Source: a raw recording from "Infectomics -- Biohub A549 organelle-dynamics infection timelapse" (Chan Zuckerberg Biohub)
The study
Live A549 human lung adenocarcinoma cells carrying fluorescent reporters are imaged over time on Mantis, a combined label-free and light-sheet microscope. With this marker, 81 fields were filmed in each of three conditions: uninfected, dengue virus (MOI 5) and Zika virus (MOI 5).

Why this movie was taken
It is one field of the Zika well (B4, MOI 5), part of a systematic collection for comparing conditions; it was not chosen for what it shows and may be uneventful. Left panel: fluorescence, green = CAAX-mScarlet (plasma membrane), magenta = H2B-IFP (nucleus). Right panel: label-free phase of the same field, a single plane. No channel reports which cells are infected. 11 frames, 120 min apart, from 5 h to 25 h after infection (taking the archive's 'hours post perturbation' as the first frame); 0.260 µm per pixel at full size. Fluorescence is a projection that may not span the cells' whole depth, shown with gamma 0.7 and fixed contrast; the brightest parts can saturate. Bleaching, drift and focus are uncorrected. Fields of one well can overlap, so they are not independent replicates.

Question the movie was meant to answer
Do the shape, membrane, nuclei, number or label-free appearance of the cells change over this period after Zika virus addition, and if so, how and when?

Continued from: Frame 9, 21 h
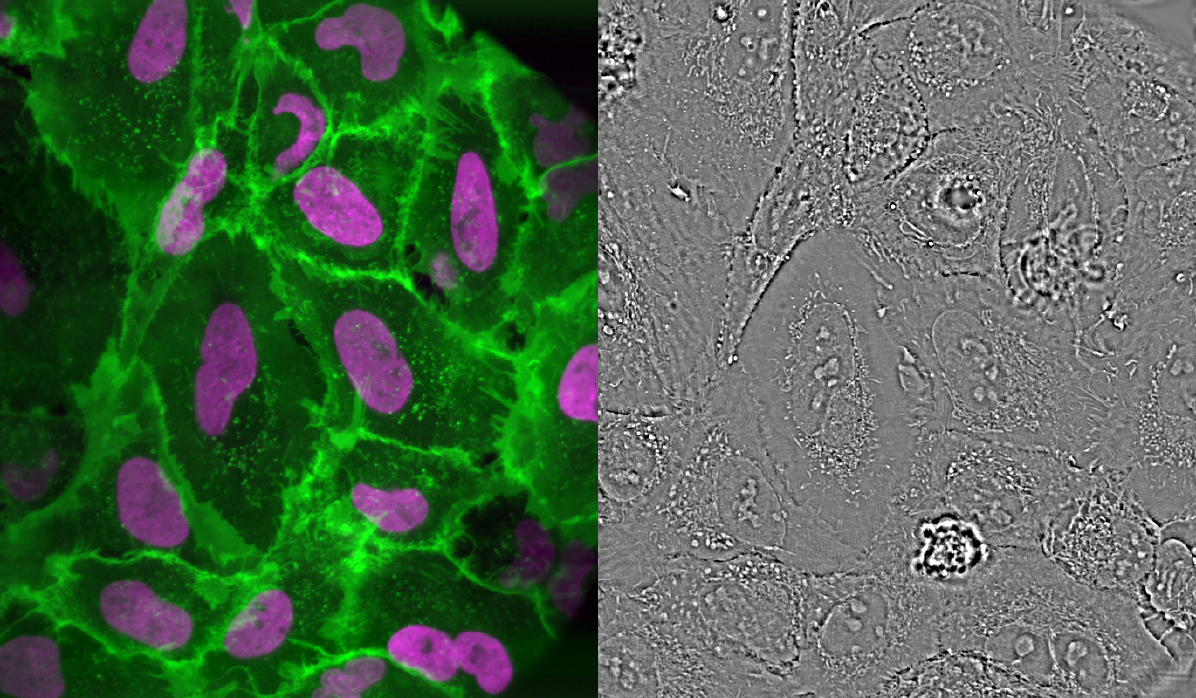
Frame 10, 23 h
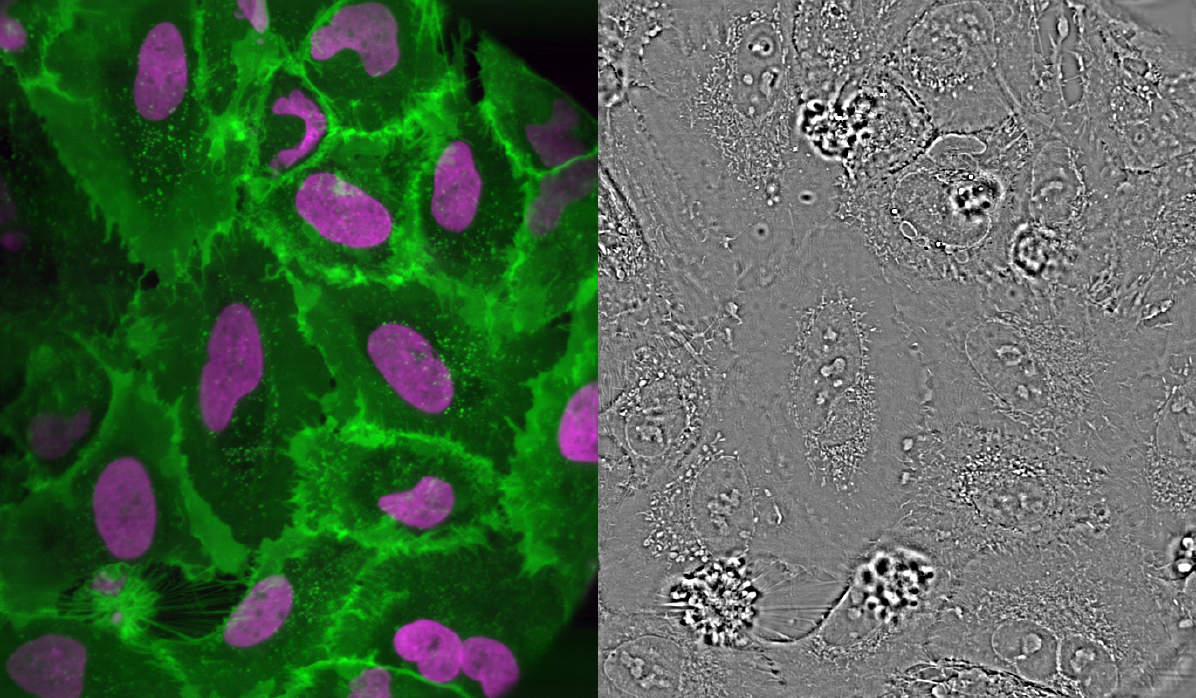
Cell loss has become more frequent. At lower left, one cell is dying by collapse: its oval nucleus has broken into small H2B fragments within a tight CAAX-positive knot, phase shows a blebbing ball, and taut retraction fibres radiate across the space it left, so its adhesions are outlasting contraction of the body. This pattern fits apoptosis, not mitosis. The elongated, waisted nucleus below the top edge has also gone, with a new refractile cluster beside the compact cell, so it probably died too. Its neighbours already cover the site.

The coarse cell at lower right and the dim-nucleus cell beside it have both disappeared. A refractile body with a thin H2B scrap lies at the field edge where the outer nucleus was, so at least one of them probably died, though the other may have left the field; the ruffled neighbour now spreads there. The third corpse has lost its H2B remnant and compacted. The second has instead loosened into a larger cluster of round vesicles beside another cell's nucleus, so simple steady shrinkage was too tidy a reading.

Clustered late deaths fit Zika cytopathy better than before, but this field cannot exclude background apoptosis. Surviving cells remain spread, without widespread vacuolation.

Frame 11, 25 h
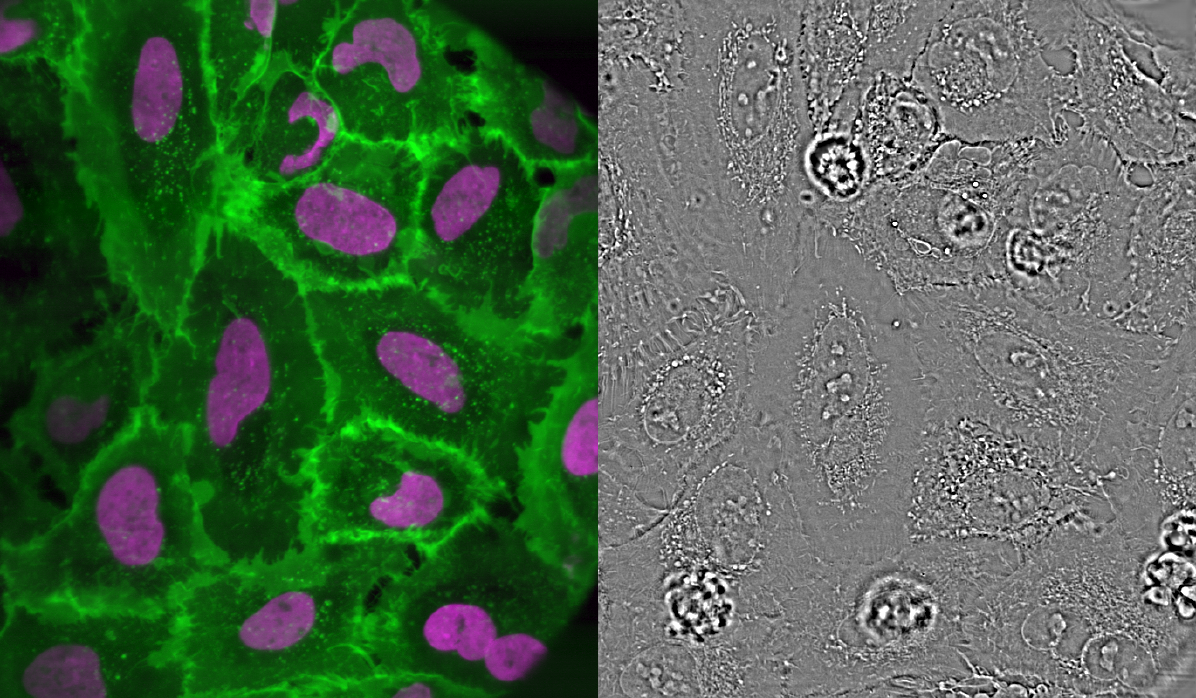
The sheet has mainly been repairing itself and clearing remains. The lower-left cell that was breaking up at 23 h has lost its H2B fragments, CAAX-positive knot and radiating fibres. Its neighbours' lamellae now cover the site, leaving a compact refractile ball in phase. The corpses below the centre and near the top have also tightened into rounded bodies, suggesting engulfment, though phase alone cannot separate that from debris lying on top. At the right edge, a larger refractile cluster now holds small H2B fragments, which makes death of a cell there more likely than departure.

The ruffled cell has drawn in its broad skirts, small gaps have opened below it, and its notched nucleus faces cytoplasm that phase shows as coarsely granular, more than at any earlier time. The upper neighbour of the compact cell has a similar form: its bean-shaped nucleus cups a rounded mass rimmed by bright granules. In other work, most Zika-infected A549 cells gather their replication sites on one side of the nucleus by 24 h [PMC13288479], so these two may be infected, though no channel shows it.

The nuclei followed inside the field from 23 h persist, so the deaths form a cluster rather than a steady rise. Over 20 h, migration continued, one cell divided at 17–19 h and several died from 13 h onward, without widespread vacuolation. Late Zika-induced apoptosis is plausible, but uninfected fields are needed to test it.

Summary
A549 epithelial cells form a thin, motile sheet in which CAAX-mScarlet marks membrane edges and overlaps, and H2B-IFP marks chromatin. From 5 to 11 h the cells crawled, drew out retraction fibres and reshaped their contacts, with no visible death. At 13 h a central cell collapsed, probably by dying. A second cell died with apoptotic features by 19 h, and a third probably died by 21 h. By 23 h a lower-left cell was fragmenting, another near the top had probably died and at least one at the right edge was reduced to refractile debris with H2B scraps, giving about six losses, with a possible seventh at the upper left. One cell divided: its chromosomes were condensed at 17 h, and two daughter nuclei flanked a new border at 19 h.

After each loss, neighbours spread over the space, so the sheet stayed nearly continuous. The remains usually lost H2B within one or two frames and compacted beside living nuclei, probably by engulfment in some cases. Cells also moved in from outside, and by 25 h the field held at least as many nuclei as at 5 h, despite the deaths.

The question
Yes, the cells changed, but the movie only partly answers the question because it cannot assign the changes to Zika. Shape and membrane contacts changed throughout by migration, closing most of the open margin between 11 and 17 h. Chromatin fragmentation was clearest at 19 and 23 h, and refractile remains appeared in phase from 13 h. Several surviving nuclei were notched or hooked by 21–25 h, though some irregular nuclei were present earlier. In phase, the ruffled cell's perinuclear cytoplasm became steadily coarser, most of all by 25 h. Nuclear number is a poor readout because cells cross the field edges. Widespread vacuolation never appeared here, although another field of this Zika well contains cells ringed by large vacuoles from 19 h. Of three uninfected fields compared, all showed mitosis and one showed two apoptotic deaths, so death alone is not specific; more deaths here is suggestive only. In other work, low-dose Zika did not raise an apoptosis marker in wild-type A549 cells [PMC7349056]. Background apoptosis, crowding or light damage could contribute; infection markers and scoring across all matched fields are needed.

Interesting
1. Nuclei became hooked or notched around their own granular cytoplasm in the compact cell near the top (bent from 9 h, a deep crescent by 21 h), its upper neighbour (from 17 h) and the ruffled cell (from 21 h). In the upper neighbour, the nucleus cups a rounded mass rimmed by granules at 25 h. In other work, Zika gathers endoplasmic reticulum into one large compartment beside the nucleus, which turns bean-shaped, in most infected cells by 24 h [PMC8699624]. This is the movie's most Zika-like sign, but infection is still a guess: uninfected fields also contain lobed nuclei, and the 9 h bend is early. Stain for viral NS3 or dsRNA, endoplasmic reticulum and Golgi, and score nuclear shape blind.

2. Corpse material stayed beside the upper central nucleus from 15 to 25 h, shrinking into a rounded body. This suggests a neighbour engulfed it, with moderate confidence; in principle that could carry virus between cells. Test with three-dimensional imaging, a LAMP1 or pH-sensitive marker, and viral antigen staining.

3. Only one division was recognised in 20 h, and it completed normally. Whether that cell was infected is unknown, and other short mitoses could fall between frames, so one event cannot show slowed division. Test with faster imaging, a FUCCI reporter, viral antigen staining and matched controls.

